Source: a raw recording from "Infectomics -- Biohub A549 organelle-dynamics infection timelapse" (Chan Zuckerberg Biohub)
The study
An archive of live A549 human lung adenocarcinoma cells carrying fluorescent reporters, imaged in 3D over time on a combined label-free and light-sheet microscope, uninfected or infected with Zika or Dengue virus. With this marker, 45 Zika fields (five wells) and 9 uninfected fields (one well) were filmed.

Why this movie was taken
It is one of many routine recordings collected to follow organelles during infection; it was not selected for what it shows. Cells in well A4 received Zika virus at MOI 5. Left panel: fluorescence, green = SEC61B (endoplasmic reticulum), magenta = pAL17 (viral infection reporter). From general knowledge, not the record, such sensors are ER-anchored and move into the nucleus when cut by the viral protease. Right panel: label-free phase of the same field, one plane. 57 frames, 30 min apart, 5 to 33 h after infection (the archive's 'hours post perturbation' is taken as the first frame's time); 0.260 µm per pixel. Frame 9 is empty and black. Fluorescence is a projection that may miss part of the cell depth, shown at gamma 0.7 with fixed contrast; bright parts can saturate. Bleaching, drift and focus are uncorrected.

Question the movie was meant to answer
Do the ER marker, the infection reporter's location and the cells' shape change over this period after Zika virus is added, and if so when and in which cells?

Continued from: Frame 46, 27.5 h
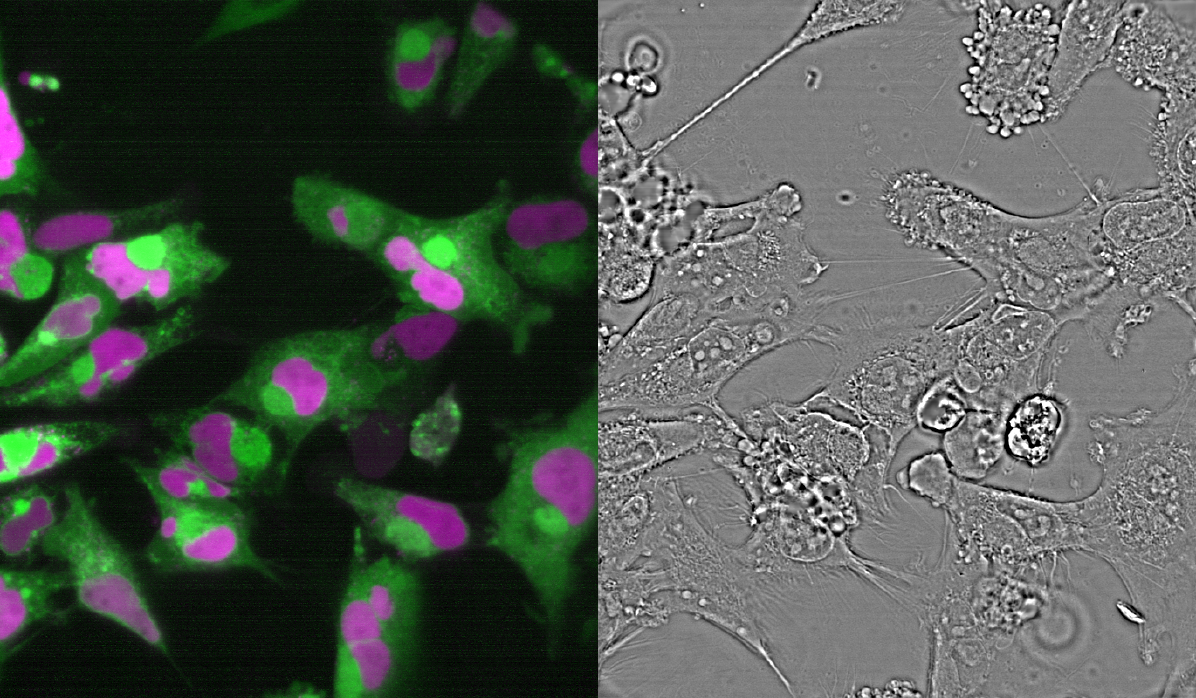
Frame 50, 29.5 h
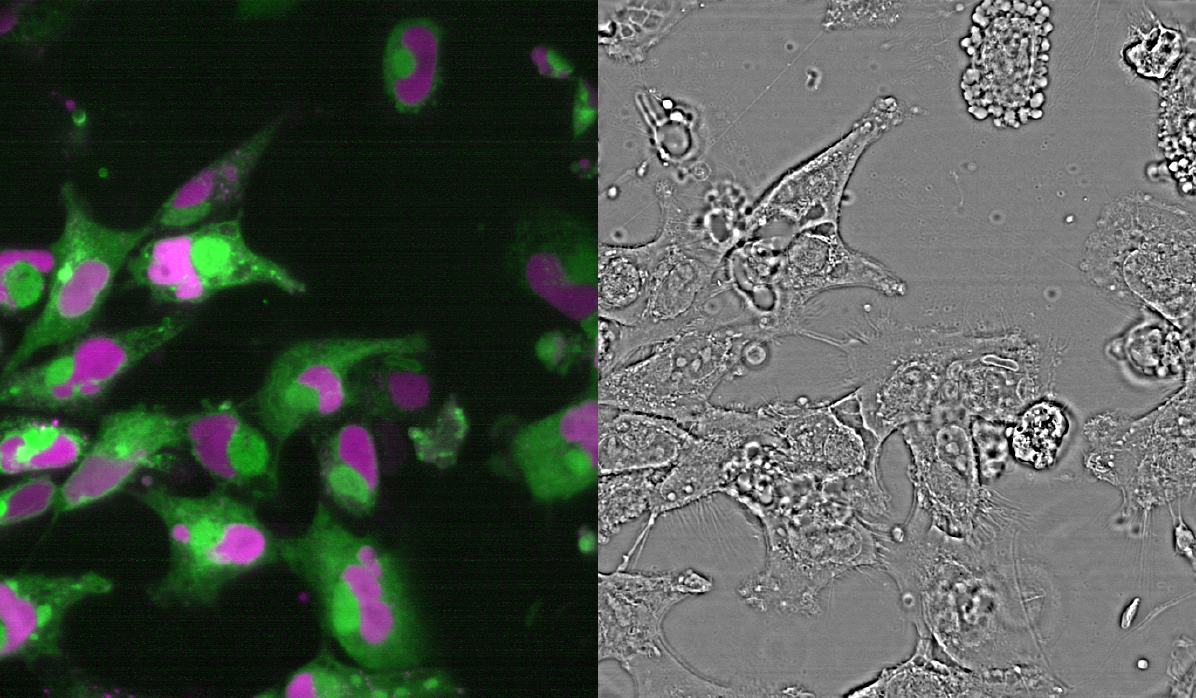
Cell loss now reaches cells with long-standing ER masses, while other cells bleb and recover. The upper-central folded-nucleus cell and its crescent-nucleus neighbour pull apart, joined by a thinning strand at 28.5 h, and both still have intact nuclei at 29 h. By 29.5 h neither is recognisable: a refractile body with dim SEC61B and pAL17 remnants sits where the folded-nucleus cell was. That cell probably died abruptly; its neighbour may have died, detached or recoiled out of view.

Left of centre, a small cell with a lobed nucleus breaks into pAL17-containing fragments by 28 h, fitting apoptosis. The cell touching it rounds and blebs at the same time but keeps its nucleus and has re-spread by 29.5 h; a lower-central cell recovers similarly. Blebbing therefore partly reflects reversible contractility.

The upper-right cell still blebs after two hours, its nucleus now curved around the ER mass, making rapid apoptosis less likely there. No division is clear.

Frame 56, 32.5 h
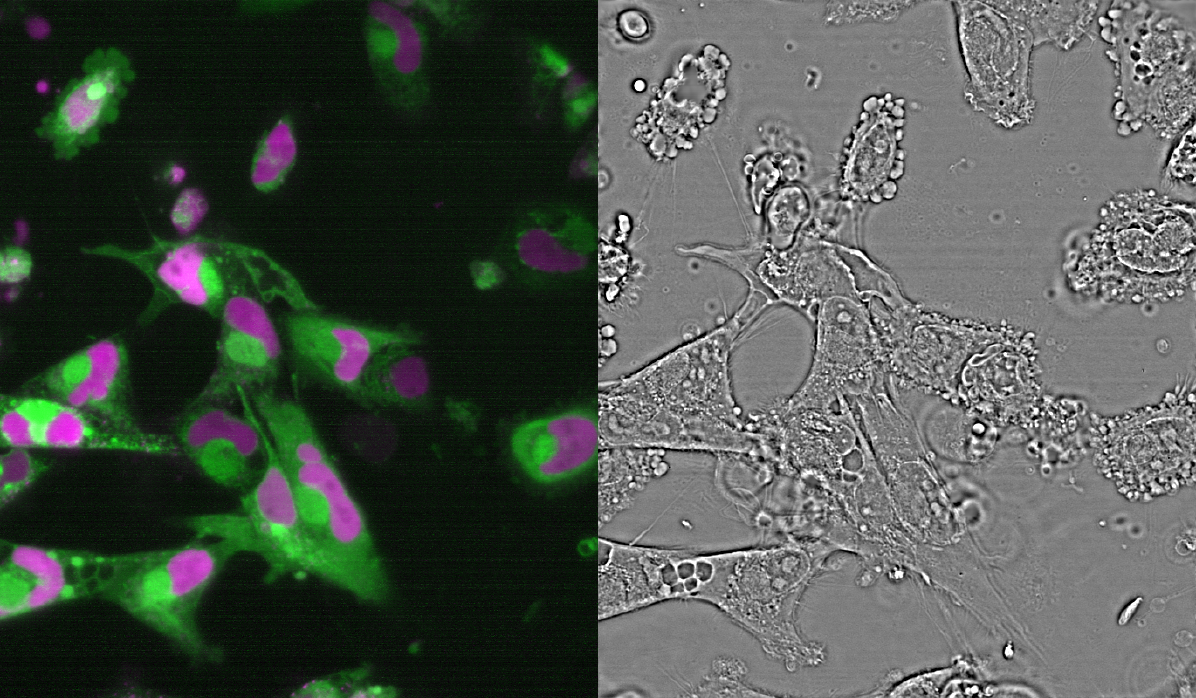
Motility, contraction and ER accumulation now reshape the surviving nuclei together. A left-central cell with a pale nucleus and no large SEC61B ball squeezes across its neighbour: its nucleus becomes a narrow strip at 30 h, curves around that neighbour's ER ball by 31.5 h, then reopens into an oval. Crawling alone can therefore bend a nucleus reversibly. By contrast, the left cell's nucleus stays pinched into two lobes around its persistent ER mass.

SEC61B also begins to outline clear spaces in the bright central and lower-left cells, and the latter shows matching vacuoles in phase. Zika-induced vacuoles originate from the ER in other cell types (reviewed in PMC7697661), but ER could simply be squeezed around other vacuoles.

Cells are still being lost. A left-edge cell rounds and its reporters blend, suggesting death, and near the bottom a blebbed body containing SEC61B and pAL17 at 32 h is gone by 32.5 h, so it probably died and detached. Blebbing remains a poor guide: two upper-left cells withdraw and bleb yet keep labelled nuclei, and the upper-right blebbing cell re-elongates by 32.5 h, weakening the early-apoptosis reading. No division is clear; nuclear pAL17 remains widespread.

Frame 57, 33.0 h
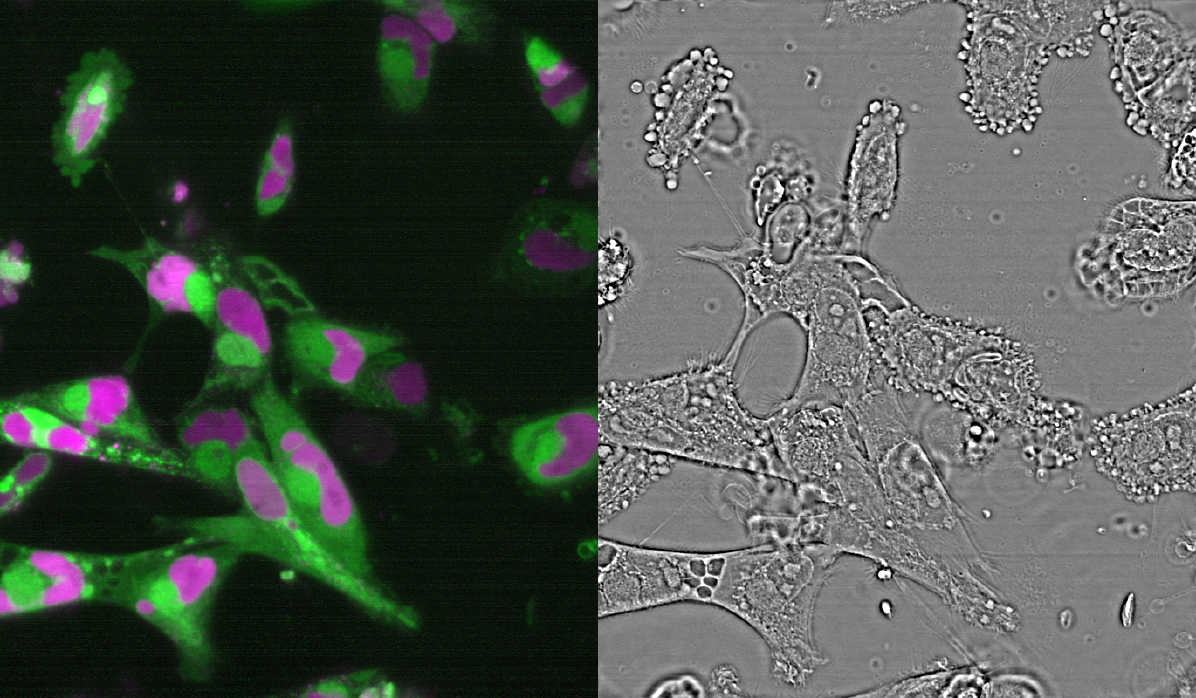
At 33 h the survivors are still remodelling nuclei and edges around stable ER masses; no new division or confirmed death is clear. Above the two-lobed left cell, a long nucleus shortens into a compact, knobbly one beside its unchanged SEC61B ball, leaving a small bud. The lower-central cell's nucleus becomes lobed, and the small pAL17-containing body that has travelled with it since about 20 h is still present, so it is a long-lived micronucleus or bud that has not stopped this cell surviving. The pale-nucleus cell keeps a smooth oval and extends a long SEC61B-rich process.

Blebbing again comes and goes: the top cell's smooth edge becomes blebbed, while a right-edge cell spreads a web-like margin. The lower-left vacuoles persist in phase, though their SEC61B outlines are fainter.

Across the movie, pAL17 entered nuclei cell by cell from about 8 h and was mainly nuclear by about 16.5 h, ER masses accumulated from about 10 h, and deaths clustered after 22 h. Uninfected cells in another well instead close their gaps, keep a reticular ER and retain pAL17 in it. Infection is therefore the likely cause of the population changes, although division, contraction and motility shape individual nuclei.

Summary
These A549 cells carry SEC61B in the ER and pAL17, a probable ER-anchored sensor of the Zika protease. Zika concentrates ER into perinuclear replication compartments in other work (PMC10754076). From 5 to 8.5 h the monolayer was nearly continuous and dividing, with reticular ER and with pAL17 in ER, puncta and, more weakly, nuclei. Mitosis dispersed the nuclear reporter and daughters re-imported it, so a soluble pool already existed. From about 8 h single non-dividing cells began moving pAL17 from ER to nucleus; by 16.5 h most visible interphase nuclei held it, with a central cell among the last (15–16.5 h). From about 10 h ER gathered into compact perinuclear masses and nuclei bent around them, some reversibly. Cells with masses still divided at about 16.5, 19.5 and 24.5 h. From 22.5 h apoptosis-like deaths, contraction and emigration opened the layer; by 33 h survivors were narrow or blebbing, most with large ER masses and bent nuclei.

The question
Largely answered. All three features change. SEC61B goes from a network (5 and 8.5 h) to compact masses (16.5, 25.5 and 33 h) in most surviving cells. In tracked non-dividing cells the nuclear-to-ER pAL17 ratio stays near 0.4–0.7 at first, passes 1 between 8.5 and 16 h depending on the cell, and reaches 1.5–4.7; across the field the pAL17–SEC61B correlation falls from 0.77 at 5 h to 0.13 at 18.5 h. A dengue protease sensor has similar timing, starting near 8 h and half-maximal near 14 h (PMC9640912). Shape loss comes last, mostly after 22 h. The population order is roughly ER and reporter together, then shape, but individual cells vary. Three Zika fields from other wells show the same loss of correlation, ER masses and late blebbing. Two overlapping uninfected fields, which partly share cells, do not: the correlation stays near 0.6–0.75, ER stays reticular and the layer closes. This makes infection the likely cause and argues against overexpression, bleaching or division alone. Lobed nuclei and weak nuclear pAL17 occur uninfected too, so neither marks infection by itself. Only one uninfected well exists, and no viral protein was stained.

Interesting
1. Dividing cells passed the SEC61B mass to one daughter (about 17, 19.5 and 24.5 h), and one daughter without it formed a new patch by 26.5 h. The mass may be a cohesive body that infection can rebuild. Inheritance is fairly certain and no such mass was seen in the uninfected fields; its viral content is untested. Stain for dsRNA and NS3, and use correlative electron microscopy on dividing infected cells.

2. Cells repeatedly blebbed and then re-spread (22–22.5 h and 27.5–32.5 h), and one blebbing, rounded cell divided at 24–24.5 h. Blebbing may report raised cortical tension or weak adhesion more than death. I am fairly confident of recovery, unsure of cause. Add a caspase reporter and membrane-integrity dye, and inhibit ROCK or myosin.

3. Reporter release and ER condensation need not come in a fixed order. The left-central cell had a bright ER mass by 10 h; the central cell filled its nucleus by 16.5 h but gathered ER against it only at 21 h. Differences in viral protein level, timing of entry or SEC61B expression could explain this. Confidence is moderate, from few tracked cells. Track both features in all cells with a protease inhibitor arm. Fading pAL17 puncta are no guide: they decline as strongly in uninfected fields, probably through bleaching or turnover.

